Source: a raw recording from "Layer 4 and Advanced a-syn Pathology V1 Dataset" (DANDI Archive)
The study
Alpha-synuclein preformed fibrils, which seed Lewy-like aggregates, were injected into mouse primary visual cortex (V1). Neuronal calcium was then imaged in vivo, in layer 4 (Scnn1a-Cre:GCaMP8s mice, 3-6 months after injection) and at an advanced stage of pathology (Thy1-jRGECO1a mice, 11-13 months).

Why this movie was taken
It is one of many recordings, a visual stimulation run (labelled DG, read as drifting gratings) in a live Thy1-jRGECO1a mouse 12 months after injection. The file does not say whether this mouse got fibrils or was a control, and stimulus times are not stored. Two-photon imaging of jRGECO1a, a red calcium indicator in excitatory neurons that brightens when they fire; it does not label aggregates. Left: fluorescence, fixed contrast. Right: same field, dF/F above each pixel's 30th percentile in this clip, black 0%, white +49%; fine speckle is noise and embossed edges are tissue motion. Imaged at 10 Hz, four raw frames averaged per movie frame (0.4 s); 150 frames, 0 to 59.6 s, excerpted from a longer run (raw frames 75-674 of 1500). Frames were rigidly aligned and smoothed in space and time, so brief events are blurred; bleaching was not corrected. Spatial scale not recorded; orientation may be rotated or mirrored.

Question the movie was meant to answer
Which parts of the field, if any, change in calcium signal during the run, when, and are changes isolated or shared?

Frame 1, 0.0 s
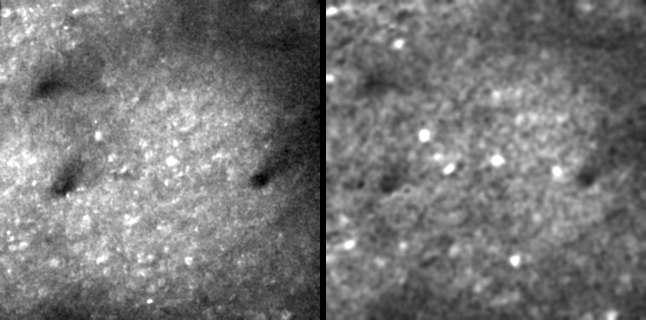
This is the visual cortex (V1) of a living mouse, where excitatory neurons sit in a dense neuropil of dendrites, axons and synapses. When these neurons fire, calcium enters through voltage-gated channels and binds jRGECO1a, which brightens within tens of milliseconds and fades over several hundred, so the signal follows spiking with a lag. In healthy V1, drifting gratings drive subsets of cells according to orientation and direction, while running and arousal can shift many cells together. Alpha-synuclein is normally a presynaptic protein; the study asks whether long-standing aggregates alter this activity, but this animal's treatment is unknown.

The network is already active as the excerpt opens, 7.5 s into the run. Roughly ten compact sites, probably small cell bodies or thick processes, stand near or above +49% over their own baselines, scattered among quieter tissue, which suggests sparse activity. The neuropil between them is modestly raised, perhaps from shared input, though uncorrected bleaching could also lift the first frames. Dark, unlabelled gaps are probably blood vessels, which carry no indicator. Bright spots in raw fluorescence need not be firing: this indicator is known to accumulate in lysosomes, so change over time is the better test.

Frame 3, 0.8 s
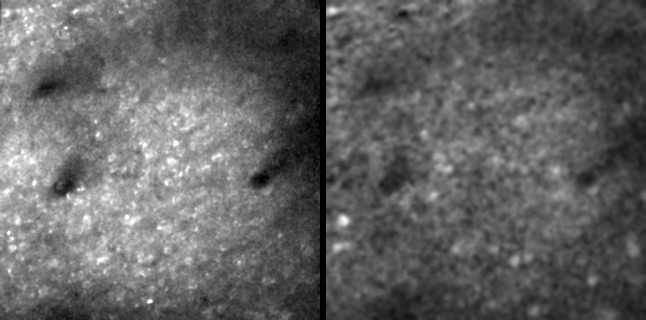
The neurons active at the start are returning to rest. Nearly all of the compact sites dim by 0.4 s and are close to their surroundings by 0.8 s, as expected when firing stops, pumps and exchangers clear calcium, and jRGECO1a releases it. Their overlapping decline suggests that they had fired within a similar window, perhaps under a common drive, but their onsets precede the excerpt.

One site near the left edge does the opposite: it brightens by 0.4 s and is still raised at 0.8 s, while its close neighbour fades. This is probably a separately timed burst.

The neuropil falls too, too quickly for ordinary bleaching, so the earlier elevation more likely reflected shared synaptic and axonal activity. A small tissue shift could contribute, but many bright puncta in raw fluorescence persist, arguing against a large loss of focus. Those steady puncta also fit accumulated indicator rather than firing.

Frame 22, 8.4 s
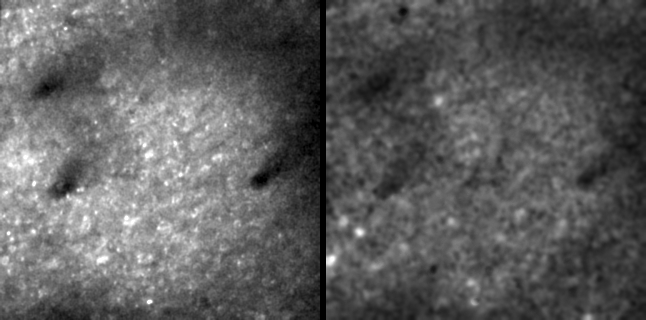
Small groups of neurons take turns firing rather than the whole population firing together. About half a dozen compact sites, probably cell bodies, are bright at 2.0 s, and by 3.2 s most have faded while others stand out. One site low in the field is raised at 2.0 s, stronger at 3.2 s and nearly back to rest at 4.8 s; another, low on the left, is bright at 4.8 and 6.0 s and largely gone by 7.2 s. Signals lasting this long outlive the decay from a single spike, so these cells probably fired repeatedly.

The neuropil adds a slower, shared component: it is broadly raised around 4.8-6.0 s and lower at 7.2 s, as if common input or arousal rose and fell, though embossed edges at upper left show tissue motion that may contribute. By 8.4 s only a few sites remain active, mostly toward the left edge. Changing orientation drive could produce this turnover, as could spontaneous activity; without stimulus times they cannot be separated.

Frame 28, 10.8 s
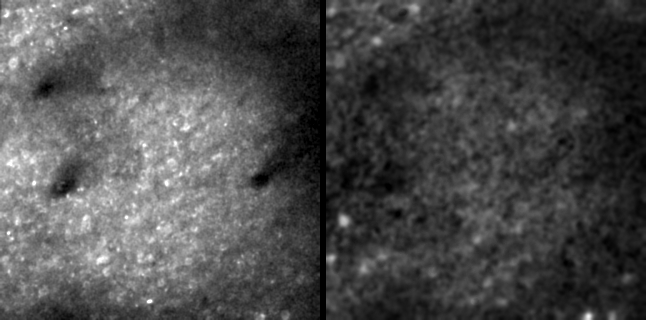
Individual neurons fire in a staggered sequence, then the shared neuropil signal falls. A compact site low on the left, probably a cell body, rises at 8.8 s, peaks near 9.2 s and is almost gone by 10.0 s. It is the cell that was bright around 5 s, so its two peaks are about 4 s apart. A central site starts faintly at 9.2 s, is strongest at 9.6-10.0 s and fades by 10.8 s; a neighbour joins only at 10.0 s. Their different onsets argue against one synchronous volley and fit small sets of cells driven at different moments, perhaps by changing grating input. Each signal appears to last about a second, but temporal averaging and smoothing would stretch even a very brief burst to most of that, so the firing itself may be much shorter.

One left-edge site active at 8.4 s goes quiet, then brightens again near 10.4 s, probably a second burst.

From 10.0 to 10.8 s the neuropil dims broadly, most strongly toward the left and right sides, suggesting waning common input. However, embossed edges return at upper left, so tissue motion, including an axial shift, may account for part of the fall.

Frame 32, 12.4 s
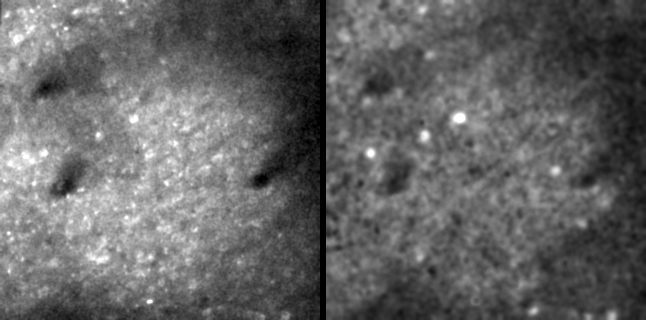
Local firing gives way to a broader rise that is harder to interpret. One compact site, probably a cell body, switches on at 11.2 s, is strongest near 11.6 s and remains bright at 12.0 s, while the left-side site from the previous interval fades. This resembles the earlier staggered bursts.

Between 12.0 and 12.4 s, three nearby sites brighten together and another appears near the right-hand vessel, as the neuropil rises across much of the field. Vessels stand out because they lack indicator and do not share the increase. A common drive, such as a grating response or arousal, could recruit both cells and neuropil.

The first site vanishes within 0.4 s of 12.0 s. That fits the end of a burst, because jRGECO1a in Thy1 mice loses half its signal in only 0.11-0.18 s (PMC6181368). However, many raw puncta soften at 12.4 s, so the focal plane has probably shifted and some new sites may be cells brought into view. Movement during running could produce both effects, but running is not recorded here.

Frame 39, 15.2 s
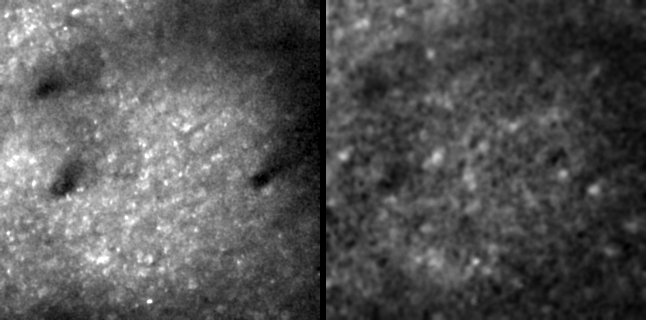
Activity moves between small sets of neurons while the shared neuropil elevation drains away. Of the three sites that lit together near the left vessel, one fades by 12.8 s, the brightest is about half as strong at 13.2 s and gone by 14.0 s, and the third dims through 13.6 s. Meanwhile more compact sites brighten at 13.2-13.6 s than at any earlier moment, including cells below that vessel, at upper left and a pair low in the field. By 14.4 s a central cluster is prominent; one member of the low pair persists as another site appears beside it. Most then fade together by 15.2 s.

Staggered onsets fit small groups firing in turn, perhaps under changing visual input, and the fades are within the decay expected of jRGECO1a in Thy1 mice. The recruitment at 13.2-13.6 s follows the neuropil peak of 12.4-12.8 s, as a shared drive might produce. Yet fine structure is softest in just this stretch, and a fine oblique process has become clearer in raw fluorescence by 15.2 s, so the focal plane moved. The crowd of sites and the broad neuropil fall could therefore reflect a common input that came and went, refocusing, or both.

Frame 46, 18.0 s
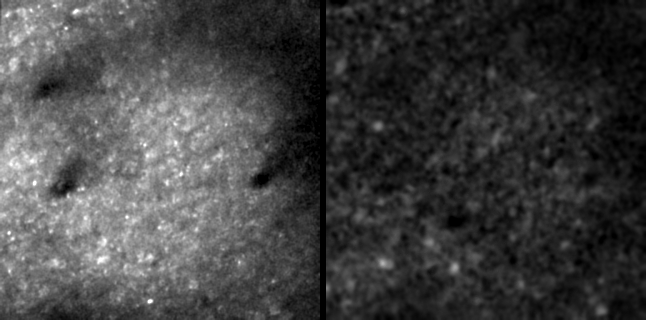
Firing passes from the upper field to the lower left, then most of the population falls quiet. The central site near the left vessel holds through 15.6 s and is gone by 16.0 s, while several upper sites brighten. Two upper right of centre stand out at 16.0 s: one has faded by 16.8 s, but its neighbour stays bright until then and dims by 17.2 s. These different durations suggest separate spike bursts.

A cell below the left vessels is clear by 16.8 s and strongest at 17.2-17.6 s, brightening in raw fluorescence too. It is the cell that peaked near 5.2 and 9.2 s, so its gaps have been about 4 and 8 s, which hints at a drive that repeats every four seconds. It is much weaker at 18.0 s.

The neuropil declines in stages to its lowest level of this interval at 18.0 s, consistent with waning shared input. Yet the oblique process also blurs, and a small central spot stays below its baseline from 17.2 s, so a focal shift probably contributes to the final joint dimming.

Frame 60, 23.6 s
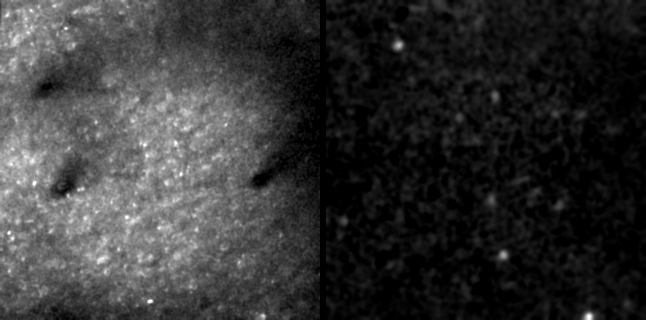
Neurons keep firing in small, changing sets, now against a neuropil signal that falls to its lowest level so far. A lower-left site flares at 18.8 s beside a short elongated signal, perhaps a dendrite, while a separate cell brightens near the right vessel. Both are weak or gone by 20.0 s, when a cell below that vessel and another at the left edge stand out. By 21.6 s different sites lead, including one low in the centre. Several active sites form small rings in raw fluorescence, supporting cell bodies, since jRGECO1a is largely excluded from the nucleus.

The neuropil rises at 18.8 s, dips at 20.0 s and partly recovers, with a raised patch below the left vessels through 21.6 s. It then drops, first across the lower left, and nearly everywhere by 23.6 s, suggesting that shared input has waned. Yet isolated cells still fire: one at the bottom edge strengthens from 22.8 to 23.6 s. The oblique process has sharpened again, so a focal shift probably deepens the fall.

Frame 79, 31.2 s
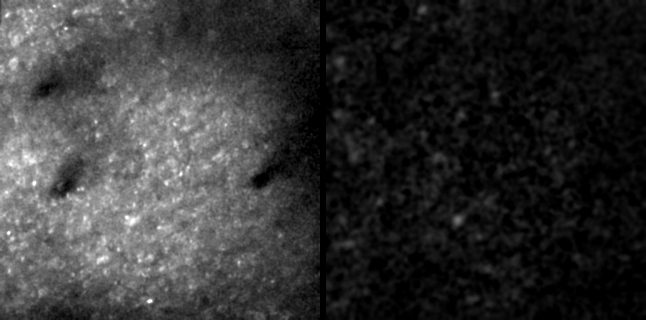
Several neurons fire again at intervals of about four seconds, while the shared neuropil signal rises and falls around them. The lower-left cell seen at 5.2, 9.2 and 17.2 s was weakly active at 21.2 s and returns near 25.2 and 29.2 s, so all its gaps are multiples of about four seconds. A ring-shaped cell just below the right vessel, active at 21.6 s, is strong at 25.2 s. These repeats suggest timing by a regular input such as a cycling grating, though without stimulus times that remains an inference.

Other firing is weaker or less regular. A central site right of the left vessels rises modestly near 24.8 and 29.6 s. A lower-central cell is weakly raised at 26.0 s and clearer at 31.2 s, brightening in raw fluorescence too. At 27.2 s a ring-shaped cell at the upper left edge is strongly active while the neuropil sinks, so single-cell firing does not need a broad rise.

The neuropil rises at 24.4 s, strongest at lower left, falls to its lowest level so far by 27.6-28.0 s, rebounds at 28.8 s and wanes again. Such recovery argues against bleaching and fits fluctuating common input, though the oblique process blurs, so focus may contribute.

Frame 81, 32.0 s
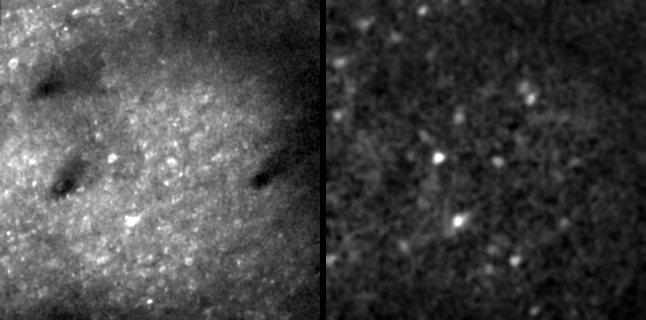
A larger set of neurons is recruited within 0.8 s than in the preceding quiet stretch, and the shared neuropil signal rises with them. The lower-central cell leads: already faintly active at 31.2 s, it climbs steadily to 32.0 s with a short tapered extension, probably a proximal dendrite filled with calcium. The central site right of the left vessels follows steeply at 31.6 s, and a weaker site above it also brightens. A cell further right and a pair toward the upper right become clear only at 32.0 s, along with sites low in the field and at upper left.

This overlapping but graded recruitment fits a common drive, such as a grating response or arousal, reaching cells with different strengths or latencies. The two strongest cells also brighten in raw fluorescence, supporting real bursts. However, fine raw puncta soften at 32.0 s and small spots drop below their surroundings, so a focal shift may have brought some late sites into view.

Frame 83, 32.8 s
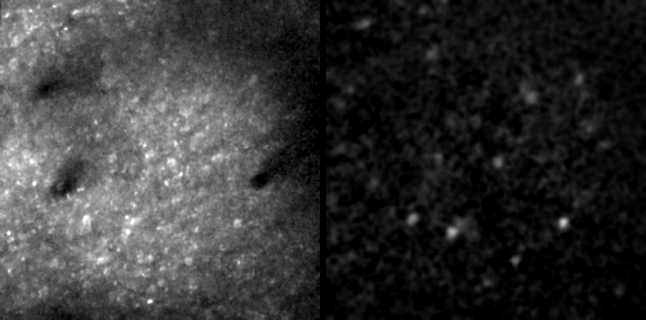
The burst recruited by 32.0 s ends within 0.8 s, as firing hands over to a few different neurons. The central cell right of the left vessels dims steeply at 32.4 s and is barely above its surroundings by 32.8 s, while the lower-central cell fades to a diffuse remnant. Both dim in raw fluorescence too, consistent with spiking having stopped and calcium being cleared.

A separate compact neighbour just below and left of that cell stands out at 32.4 s and outlasts it. The cell below the right vessel, faint at 32.0 s, is bright by 32.4 s and stays so; a ring-shaped cell below the left vessels emerges last. These staggered onsets suggest separately timed bursts, perhaps from changing grating drive.

The neuropil falls almost everywhere, as if shared input had waned. However, fine raw puncta sharpen by 32.8 s, so refocusing may deepen this fall and help swap one neighbour for the other.

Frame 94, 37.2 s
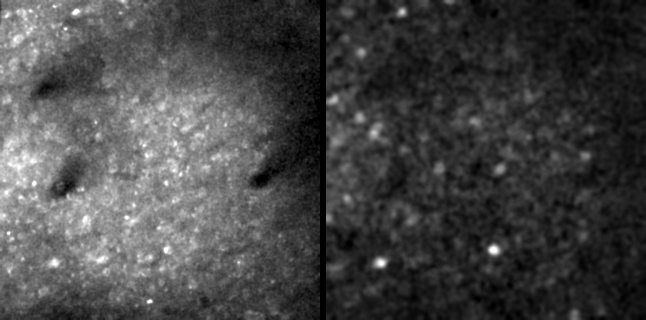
The network passes through a near-silent trough, then individual neurons restart before the shared signal returns. A central cell, faint at 32.8 s, flares at 33.6 s and brightens in raw fluorescence too, supporting a real burst; it then fades through 35.2 s, consistent with spiking slowing and calcium being cleared. The neuropil rises slightly with the flare but is nearly flat by 35.2 s, when few sites stand out.

Firing resumes at 35.6 s in the ring-shaped cell at upper left that fired at 27.2 s, weak again by 36.4 s, and in one at lower left. A bottom-central cell starts faintly at 35.6 s, peaks at 36.4 s and is still bright at 37.2 s, probably from repeated spikes. Because its peak precedes the neuropil rise, strong single-cell firing does not need a broad increase in local activity.

By 37.2 s the neuropil brightens, mainly on the left, with several small upper-left sites, as if common input had recovered. The lower-left cell last strong at 29.2 s fires again now, beside the one active at 35.6 s and eight seconds after its own last burst. However, the oblique process seen at 32.8 s is no longer distinct, so a focal shift may contribute.

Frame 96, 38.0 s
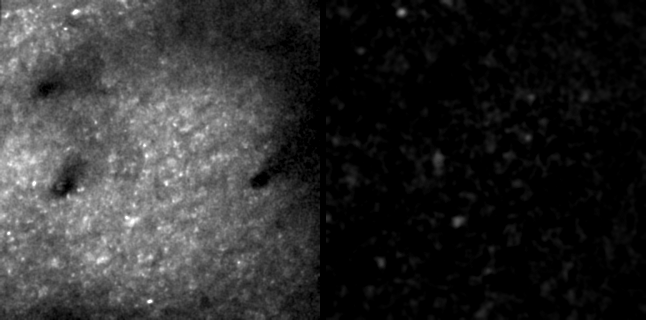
The shared recovery seen at 37.2 s was brief: within 0.8 s the neuropil falls back into a trough, with most of the field near or below its own resting level. The small upper-left sites dim along with it, as if common input had waned again.

The two strongest neurons also stop, but not in step. The bottom-central cell drops steeply by 37.6 s and is indistinguishable at 38.0 s, whereas the recurrent lower-left cell holds longer and leaves a faint remnant. Both dim in raw fluorescence, consistent with calcium clearance after bursts that probably ended at slightly different times.

Against this quiet background, a cell above and between them, faint at 37.6 s, is clear by 38.0 s and brightens in raw fluorescence. Its position and tapered shape match the lower-central cell that led the recruitment at 32.0 s, so this is probably a second, weaker burst. An elongated central signal right of the left vessels also persists. These fit isolated firing, but some fine puncta soften and the right vessel's outline changes, so a focal shift may deepen the fall.

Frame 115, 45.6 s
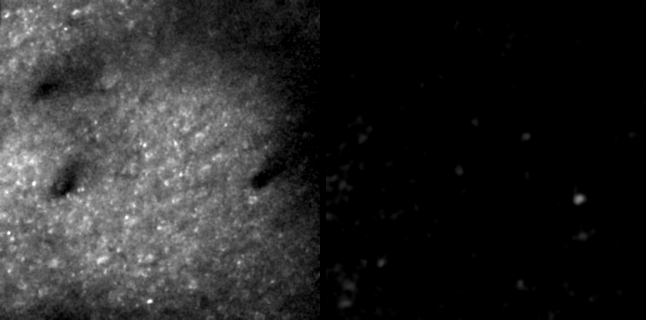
Firing spreads to a larger set of neurons as a shared neuropil rise ends, then becomes sparse again. At 39.2 s the neuropil brightens across most of the field and one cell low in the field flares, in raw fluorescence too. By 40.4 s the neuropil has dropped, yet that cell remains active though weaker, and a faint upper-right cell has strengthened. A central ring-shaped cell and several others have joined. The lower-central cell clear at 38.0 s, indistinct at 39.2 s, is weakly raised again beside a brighter neighbour. The central cell, that neighbour and at least one low right-of-centre cell were also active near 32-33 s, so part of the same group has been re-engaged about eight seconds later, as a repeating stimulus could do.

Most of these cells are quiet by 41.6 s, while patches of neuropil stay mildly raised. Different small sets then stand out at 43.2 and 44.4 s. By 45.6 s the neuropil is near its minimum, but a ring-shaped cell just below the right vessel fires strongly. It is not the cell active around 32.8 s, which lies further from the vessel, but the one that fired near 21.6 and 25.2 s. Raw puncta are sharper than at 41.6 s, so refocusing may deepen the late fall and affect which cells are seen.

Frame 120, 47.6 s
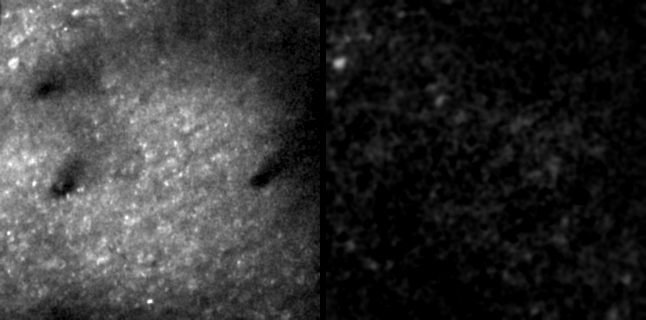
A local group of neurons fires while the shared neuropil signal is still in its trough. The cell below the right vessel dims steeply by 46.0 s, and by 46.4 s at least three close neighbours at upper left have brightened together. They also brighten as compact or ring-shaped bodies in raw fluorescence, and most raw puncta and vessel outlines hold steady, so real spiking is likelier than refocusing. In mouse V1 the tuning of neighbours is only weakly similar (PMC4974656), but shared tuning, shared visual-field input or local excitatory coupling could each explain the grouping. One of the three also fired without the others at 27.2 and 35.6 s, so they are not tightly bound, and one joint event may be chance.

The group then separates: the upper pair fades through 47.2 s and is nearly gone by 47.6 s, while the lower cell brightens again, probably with further spikes. Another site, right of the upper-left vessel, peaks at 47.2 s.

By 47.6 s the neuropil rises weakly across much of the field, after the group's onset, as if common input were recovering. Fine raw puncta soften at the same time, so focus may contribute.

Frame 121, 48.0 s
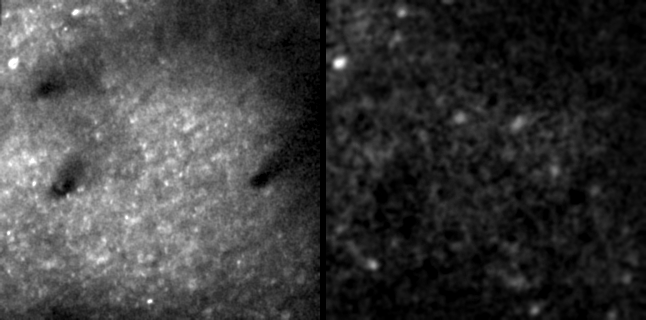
The shared input appears to be recovering, and several scattered neurons are recruited with it. The neuropil, only weakly raised at 47.6 s, brightens across most of the field by 48.0 s. This supports the earlier reading that the rise followed the local upper-left burst.

The lower cell of that group climbs to the top of the display range and brightens in raw fluorescence too. Calcium is therefore still being added, probably by a second volley of spikes, since its signal had sagged before rising again while its two neighbours went quiet.

Right of the upper-left vessel, the site that peaked at 47.2 s fades to a faint remnant while a nearby site, barely raised at 47.6 s, becomes clear. Sites right of centre, at lower left, at the bottom edge and at the top also strengthen. Their spread fits a common drive, such as a grating response or arousal. However, fine structure is at its softest of the excerpt so far, so a focal shift may contribute to the neuropil rise and to the weaker sites.

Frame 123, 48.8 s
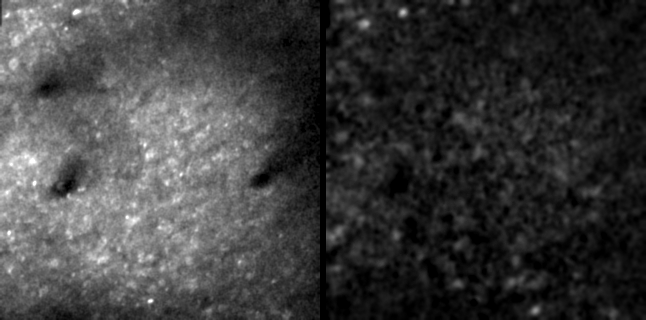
Most of the neurons active at 48.0 s stop firing, while a few near the field's margins continue. The strong cell at upper left drops steeply by 48.4 s and is indistinguishable from its surroundings at 48.8 s. In raw fluorescence its body remains as a faint ring, as expected when calcium is cleared from cytoplasm around an indicator-poor nucleus, so the burst probably ended rather than the cell leaving focus.

The other cells follow different courses. The one right of the upper-left vessel holds through 48.4 s, then fades to a diffuse remnant, whereas the upper-right and lower-left sites dim progressively. A site at the top and another at the bottom edge stay active, and a neighbour of the top site, faint at 48.4 s, becomes clear.

The neuropil stays patchily raised but does not build, so the recovery seems to have stalled. A tissue shift at 48.8 s may exaggerate the later losses.

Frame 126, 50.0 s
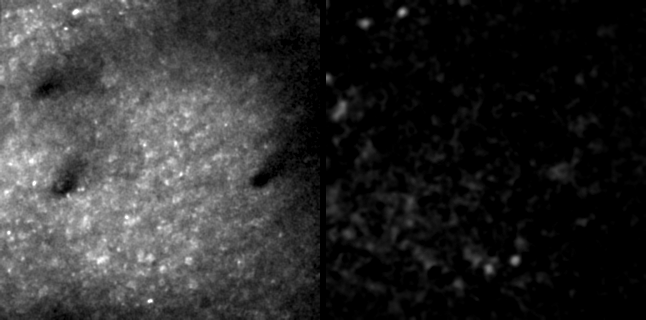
The shared neuropil signal rises briefly and then collapses, while a few neurons follow their own time courses. The recovery that had stalled at 48.8 s picks up at 49.2 s, mainly right of centre, and is patchy at 49.6 s. By 50.0 s most of the field is at or below its resting level, with a faint remnant at lower left. This fits waning common input: the fall within 0.4 s is fast but possible for jRGECO1a in Thy1 mice, which halves in 0.11-0.18 s after firing stops (PMC6181368). Fine structure also sharpens as the signal falls, so a focal change may contribute.

A low, right-of-centre cell switches on at 49.2 s, peaks at 49.6 s in raw fluorescence too, and fades at 50.0 s, when a neighbour becomes clear. This looks like two staggered bursts. A left-edge site brightens from 49.6 s, while the bottom-edge cell goes quiet.

The two top sites outlast the collapse. One is an elongated structure that is always bright in raw fluorescence, so it may hold accumulated indicator, yet it swells and dims far more than a neighbouring punctum. Calcium change in a cell or thick process is therefore likelier than a simple shift in focus.

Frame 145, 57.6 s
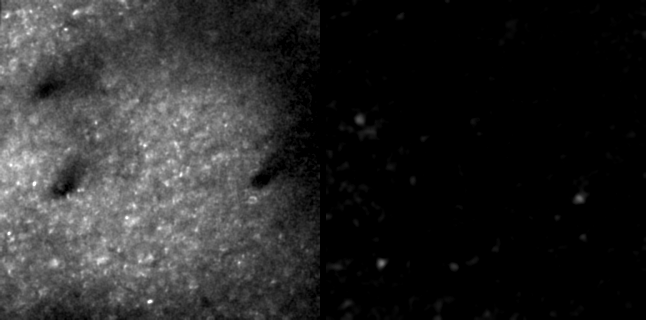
The neuropil sinks back to the low level it had near 46 s, while individual neurons keep firing at recurring times. It is lowest near 52.0 s, recovers weakly by 53.2-53.6 s, mainly at lower left, falls again by 54.8 s and returns faintly near 56.0 s. Weak, fluctuating common input would explain this; much of it lies below each point's own baseline, so the network looks more silent than it is.

Different cells lead in turn: an elongated lower-central signal at 51.2 s, probably the cell that led at 32.0 s; a bottom site at 52.4-53.6 s, joined by one at lower left; and another lower-left cell at 56.4 s. By 57.2-57.6 s the recurrent lower-left cell and the ring-shaped cell just below the right vessel are active together, both bright in raw fluorescence, supporting real spiking.

Both had fired before at related times: the lower-left cell near 5.2, 9.2, 17.2, 21.2, 25.2, 29.2 and 37.2 s, the ring-shaped cell near 21.6, 25.2 and 45.6 s. Almost all these gaps are close to multiples of four seconds, which suggests that a repeating input, probably the grating cycle, sets when they can fire, while many cycles fail to drive them strongly. Stimulus times are missing, so this is an inference.

The elongated top structure brightens again at 51.2 and 53.6 s.

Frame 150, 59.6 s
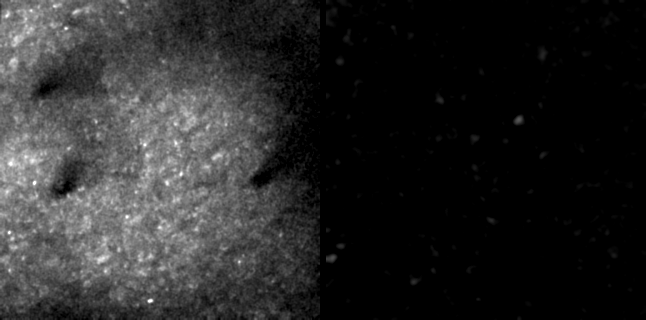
The network ends the excerpt in its quiet state, with brief, mostly isolated firing. The sites active at 57.6 s are lost or nearly lost by 58.0 s. The cell below the right vessel keeps a faint raw ring at that point, so its burst probably ended rather than the cell leaving focus. A joint loss this quick is within the indicator's decay in Thy1 mice and suggests that these cells stopped firing together, as they would when a shared drive ends.

Two distant cells then overlap. A ring-shaped one at the upper left edge, the cell that was strongest at 48.0 s, and one at the bottom edge are strongest at 58.8 s, as the neuropil rises weakly, mainly at left. The neuropil falls by 59.2 s while the upper-left cell stays active, dimming by 59.6 s; its bright raw body supports real spiking. A small site upper right of centre, faint at 59.2 s, is clear at 59.6 s, but that frame is noisier, so other weak spots are doubtful.

Across the clip, cellular changes are mostly staggered and local, while the neuropil carries a shared component partly confounded by focus. Several cells nevertheless fired at gaps near multiples of four seconds, which points to locking to a repeating stimulus that the missing times cannot confirm. Nothing here reveals treatment.

